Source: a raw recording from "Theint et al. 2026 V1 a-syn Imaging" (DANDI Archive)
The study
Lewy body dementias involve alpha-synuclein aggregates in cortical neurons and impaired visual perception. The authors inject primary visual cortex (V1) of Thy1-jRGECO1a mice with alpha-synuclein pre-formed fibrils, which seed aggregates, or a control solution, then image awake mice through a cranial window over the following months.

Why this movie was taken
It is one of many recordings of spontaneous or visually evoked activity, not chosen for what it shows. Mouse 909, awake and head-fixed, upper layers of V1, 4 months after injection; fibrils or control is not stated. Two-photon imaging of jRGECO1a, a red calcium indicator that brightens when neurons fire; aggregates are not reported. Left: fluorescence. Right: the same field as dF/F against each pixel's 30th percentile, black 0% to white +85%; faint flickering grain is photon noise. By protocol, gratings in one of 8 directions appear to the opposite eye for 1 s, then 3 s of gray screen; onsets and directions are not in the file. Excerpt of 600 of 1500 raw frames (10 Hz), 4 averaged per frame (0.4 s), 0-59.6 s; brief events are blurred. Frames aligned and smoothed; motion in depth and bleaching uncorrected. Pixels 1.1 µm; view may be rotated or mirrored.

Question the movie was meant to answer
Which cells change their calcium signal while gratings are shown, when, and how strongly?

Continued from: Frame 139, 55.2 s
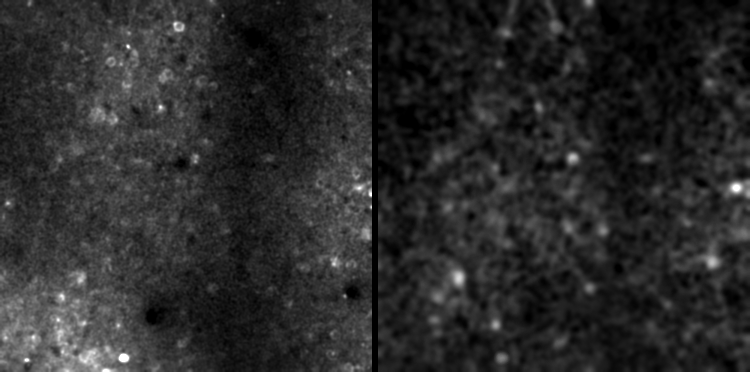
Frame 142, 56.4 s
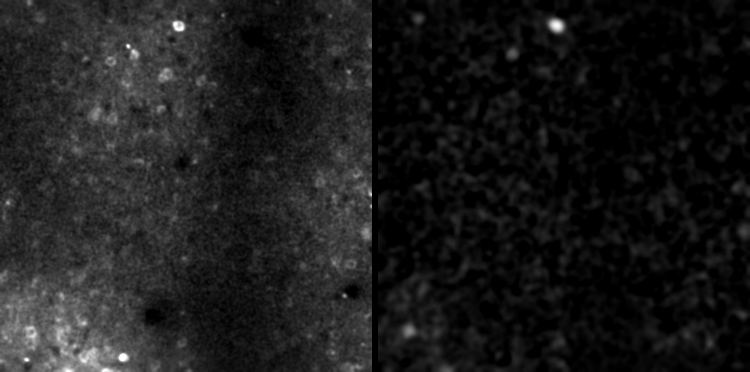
The pyramidal cells' recruitment peaks at 55.6 s, the broadest of the recording so far, hands over to a thinner set, then nearly all of it collapses, except for one soma that climbs to its maximum. At the peak about thirty somata are clearly raised, several near the top of the scale, including a soma that was only faintly raised before and two close neighbours, probably from bursts. The first has lost more than half its signal by 56.0 s, whereas the neighbours fade more slowly over two frames, as different spike endings and calcium clearance would allow.

By 56.4 s the neuropil has fallen everywhere within one frame. With a half-decay of about 0.11-0.18 s in Thy1-jRGECO1a mice (PMC6181368), withdrawal of shared input can do this, and the fixed pattern of rings and vessel holes does not change with it.

The soma that outlasts the others, one of those with a process at 55.2 s, was already moderately raised and in focus as a bright ring throughout. Late or continued spiking therefore explains its rise, though why it lags remains unknown.

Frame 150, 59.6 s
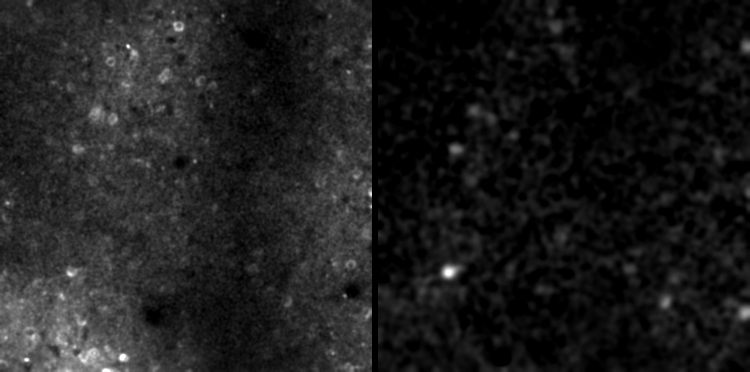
The pyramidal cells pass through a trough in which a few fire late, then a final recruitment whose strongest cells outlast the neuropil. The soma that outlasted the others at 56.4 s is faint by 56.8 s but still a clear ring, so falling calcium explains this. The corner cell is near silent at 56.8 s although the compact filled body is already raised, then fires strongly at 57.2 and 57.6 s and dims at 58.0 s, on its usual 4 s schedule.

At 58.8 s the neuropil rises broadly and three separated somata, including the 56.4 s cell, jump to high levels, two of them to the top of the scale, probably from bursts. At 59.2 s the neuropil collapses to below baseline while all three stay strong, showing that somatic calcium does not simply follow the surrounding signal. At 59.6 s one is still strong while the other two largely fade and the neuropil partly recovers.

Across the movie, recruitment recurs about every 4 s with changing members, and the corner cell follows at a fixed delay. The rhythm matches the grating cycle and the fixed structure of the tissue does not move with it, so stimulus-locked drive is the best explanation. Without stimulus times, onset versus offset and direction preference cannot be assigned.

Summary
Sensory and local input makes V1 pyramidal cells spike; calcium enters, jRGECO1a brightens, and the signal falls within a few tenths of a second as calcium is cleared. Here that activity was sparse and constantly redistributed: a few somata reached the top of the dF/F scale, probably from bursts, while most stayed near baseline. Recruitments of scattered somata and neuropil recurred about every 4 s (for example 8.4, 12.4, 16.4, 20.8, 24.8, 28.0, 31.6, 36.8, 39.2, 44.0, 47.6 and 55.6 s), with changing members and unequal strength; 55.6 s was the broadest. Many ran as relays, such as 30.8-32.8 s and 38.0-40.0 s. Between them neuropil fell to or below baseline, deepest at 34.8 s and in the long silence of 41.6-42.8 s, with other lows at 14.8, 18.8, 22.8 and 50.4 s. In those pauses a soma at the field corner fired, followed by a compact filled body; a few other cells fired alone, as at 46.4 and 51.2 s. Small bright spots, quiet rings and vessel holes looked nearly the same in active and quiet phases, so depth displacement is not the main cause of the cycle, although sharpness dropped at about 8.4-11.2 s. The movie ended with one soma still strongly raised over weak neuropil.

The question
The movie answers this in good part. Activity is locked to a 4.0 s cycle, the grating period: about 86% of strongly raised cell-frames fall in one half of the cycle (from 3.2 to 0.8 s, counted modulo 4 s), excluding the corner pair and compact body. The same rhythm appears in two other mice viewing gratings and is absent from two recordings in front of a black screen, one of them in this mouse. Stimulus-locked drive is therefore very likely, whether purely visual or partly arousal. Cells differ in reliability: the corner soma fired in every one of 15 cycles, an edge soma (15.2 s) in about 12, and most in only one to a few, as expected if direction matters. Strong somata reach about +85% or more, where the display saturates (two at 38.8 s); many others rise moderately. Because the file lacks onsets and directions, onset and offset responses, direction preference and any fibril effect cannot be assigned.

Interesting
1. The corner soma begins firing 4.0 s apart, within a frame or so, from 1.2 to 57.2 s, just as the other cells stop, for about 1 s (at 52.4-52.8 s a neighbour fires first). It could be an offset responder, or an onset responder if the others are the late ones. I am confident in the locking, unsure which. Test: align its trace to grating onset and offset, and vary grating duration.

2. Recruitment passes between cells over 0.4-2 s, sometimes with locally stronger neuropil (38.8 s). This could reflect different latencies or local shared input. The handover is fairly secure; its cause is not. Neuropil responses to gratings are more reliable than somatic ones in other V1 work (PMC5519560). Test: faster imaging over many repeats, checking whether the order persists for each direction.

3. The compact filled body brightens mostly in the second half of the cycle and is dark when the others are active. It may be a cell suppressed by gratings or excited at offset; a local shift of that one object is not excluded. I am moderately confident that it is not gauging whole-field movement. Nuclear filling was not seen when this line was described (PMC6181368), so its filled look needs explaining. Test: a z-stack, a calcium-insensitive marker, and records of running and pupil with blank trials.

